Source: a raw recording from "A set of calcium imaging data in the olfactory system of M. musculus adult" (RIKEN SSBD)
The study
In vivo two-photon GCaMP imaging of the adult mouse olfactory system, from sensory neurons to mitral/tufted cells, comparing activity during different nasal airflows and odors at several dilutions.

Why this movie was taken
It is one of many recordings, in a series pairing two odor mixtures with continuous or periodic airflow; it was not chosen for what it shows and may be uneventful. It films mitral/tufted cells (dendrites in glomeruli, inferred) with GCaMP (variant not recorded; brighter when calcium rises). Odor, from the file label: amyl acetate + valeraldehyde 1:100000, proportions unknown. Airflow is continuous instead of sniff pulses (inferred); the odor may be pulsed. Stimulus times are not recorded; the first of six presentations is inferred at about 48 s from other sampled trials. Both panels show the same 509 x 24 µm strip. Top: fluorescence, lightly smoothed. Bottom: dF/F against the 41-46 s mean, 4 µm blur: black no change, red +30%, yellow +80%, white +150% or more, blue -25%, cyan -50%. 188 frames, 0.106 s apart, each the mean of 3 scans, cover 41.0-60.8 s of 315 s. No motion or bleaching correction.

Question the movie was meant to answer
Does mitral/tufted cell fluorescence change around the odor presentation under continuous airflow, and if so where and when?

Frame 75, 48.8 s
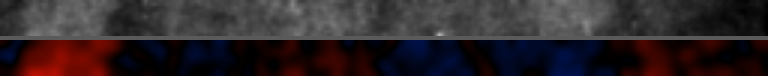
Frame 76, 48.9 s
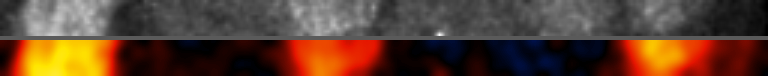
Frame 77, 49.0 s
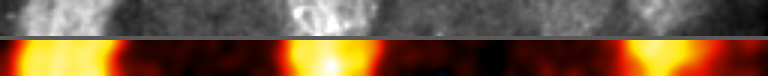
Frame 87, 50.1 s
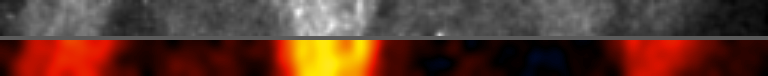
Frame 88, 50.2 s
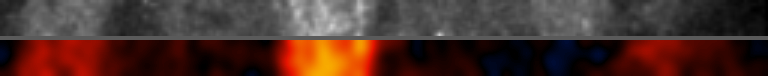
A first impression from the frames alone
The odor response comes in two synchronized waves about 0.6 s apart under airflow meant to be continuous. Calcium in three separate glomeruli rises at 48.8-49.2 s, sags together at 49.4-49.5 s, recovers together by 49.7-49.8 s and collapses together from about 50.0 s. No such rhythm appears in the preceding 7 s. According to the notes, the other continuous-airflow recording has the same two waves at the same delay, and the periodic-airflow recordings have a 0.6 s rhythm before odor. Removing the sniff rhythm therefore did not give a steady response. Candidates are pulsed odor, residual breathing that modulates odor access but not unstimulated activity, or a feedback oscillation reset by onset. The odor may be pulsed by design, which would make this ordinary.

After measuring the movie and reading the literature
Two-wave odor response probably means two odor pulses
Under nasal airflow labelled continuous, three odor-responding spots in a mouse's olfactory bulb lit up twice about 0.6 seconds apart, most likely because the odor arrived in two puffs timed by the clock that drives artificial sniffs in the sister recordings, although no record of odor delivery exists to prove it.

First, what cannot be tested here: no valve, odor or breathing record accompanies these files, sensory axons were not imaged, and each file holds one of six presentations. The two waves are seen; their cause is inferred.

Mitral and tufted cells carry the olfactory bulb's output. Their activity follows each sniff, partly because sensory neurons feel airflow as well as smell odor. Steady airflow should remove that mechanical rhythm. The first reader noticed that the odor response under steady airflow still came in two waves.

It does, in 3 of 3 responding glomeruli: peaks near 49.1-49.2 s and again at 49.7-49.8 s, 0.585-0.610 s apart. Two pulses of drive fit far better than one adapting pulse in all three (BIC difference 29-67). All 58 subregions show the dip, and non-responding tissue does not move. The isolated and dim glomeruli contain no clipped pixels. Averaging three scans cannot create a 0.6 s dip. The middle glomerulus lags by about 0.1 s, so the waves are only roughly synchronous.

The other continuous movie and both periodic movies repeat it. Across four movies, two pulses win clearly in 11 of 12 glomerulus-recordings and marginally in one; intervals are 0.57-0.65 s. These appear to be the same glomeruli in one animal. The periodic movies carry a sniff rhythm of 1.66-1.67 Hz throughout, at 8-19% in these glomeruli. The main movie has 0.6-1.7% before odor, which is noise; a few traces in the other continuous movie are borderline. Steady airflow therefore largely removed the ongoing rhythm.

Between waves, drive to the isolated and dim glomeruli of the main movie falls to 5% of its peak, but only to 21% in the middle one. In both periodic movies, isolated and dim odor peaks keep a 0.10-0.12 s lead over sniff peaks; the middle glomerulus does not.

The simplest inference is that the sniff clock opened the odor valve twice during steady flow, about 80% likely. Against a perfect clock match, half-rise intervals run longer under continuous flow, 0.635-0.73 s, probably because wave two starts on residual signal. Weak gating of odor access (about 12%) and a feedback oscillation (about 4%) remain possible. Small wobbles after wave two slightly exceed pre-odor rises in one main-movie glomerulus.

The record itself warns that odor may be pulsed. The likely paper was not accessible. Published work already shows bulb output following odor pulses at near-constant airflow (PMC9145232), and no slow rhythm under continuous clean airflow (PMC3027679). The observation is sound but probably ordinary. The claim that removing sniffs failed to give a steady response assumes a steady odor, which is untested.

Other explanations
1. Residual flow pulsation or breathing gating odor access, about 12%. For: same interval; weak flow changes below mechanical threshold could gate odor. Against: 1.667 Hz amplitude before odor is at noise in 3 of 3 main-movie glomeruli, 8-19% when flow truly pulses; drive nearly stops between waves. Some movie 15 values touch the noise limit: dim 1.7% against 95th percentile 1.5% before odor, middle 3.3% against 2.6% after it. Not excluded.
2. Feedback oscillation reset by odor onset, about 4%. Against: it must match the sniff clock and give two cycles under both airflows. For: small wobbles after wave 2 slightly exceed the largest pre-odor rise in 1 of 3 main-movie glomeruli (isolated, 0.09 against 0.07) and exceed the pre-odor 95th percentile, not the maximum, in 2 of 3 in movie 15. Not tested; the two-pulse model cannot tell pulsed odor from oscillating drive.
3. One long pulse with adaptation or onset/offset responses, about 3%. Adaptation alone is rejected in 11 of 12 fits; onset/offset was not modelled, though wave 2 beginning 0.3 s after drive stops and matching in the periodic movies argues against it.
4. Movement, clipping, averaging or display, about 1%. Against: checks. Averaging 3 scans (0.106 s) blurs peaks but cannot make a 0.6 s dip. The 41-61 s excerpt hides five presentations but does not create the dip. Focus drift was not measured separately.

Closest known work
Nearest, PMC9145232 (Dasgupta et al., passages opened): mitral/tufted cells couple to 2-20 Hz odor pulses with roughly constant airflow, better than to continuous odor for 17 of 32 cell-odor pairs at 2 Hz. Same: bulb output follows odor pulses. Different: electrophysiology, free breathing, 2 Hz. Nothing in principle is left as new if the odor was pulsed; only the same effect in glomerular calcium at about 1.67 Hz under continuous nasal flow.
PMC3027679 (rat double cannulation, passages opened): continuous clean nasal airflow gave no slow bulbar rhythm, pulsed airflow did. Same: no rhythm before odor. Different: field potentials and units.
PMC8127944 (passages opened): glomerular mitral/tufted calcium follows plume concentration. Different: awake, natural plumes.
PMC6597857 (passages opened): artificial inhalation with calcium imaging; no continuous-flow test in passages read.
PMC7378796 (passages opened): respiration locking; cites Iwata 2017.

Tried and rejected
Motion, clipping and display, repeated frames: none explains the dip. One long adapting pulse: rejected in 11 of 12 fits, marginal in the middle glomerulus of movie 15. Ongoing 0.6 s rhythm under continuous flow: not significant in the main movie; borderline in a few movie 15 traces (dim 1.7%, middle 2.7-3.3%; bright-region power ratio 3.6 before odor). Other adverse results: 11 of 56 movie 15 subregions fail the dip test, perhaps because its fixed window misses the late middle glomerulus (not checked); middle-glomerulus peak intervals in periodic movies are 0.505-0.525 s by spline but 0.57-0.585 s by fit; automatic deconvolution failed for the movie 15 middle glomerulus. Confidence intervals in a check are narrower than the residuals justify and are not used. A check failed for a missing module.

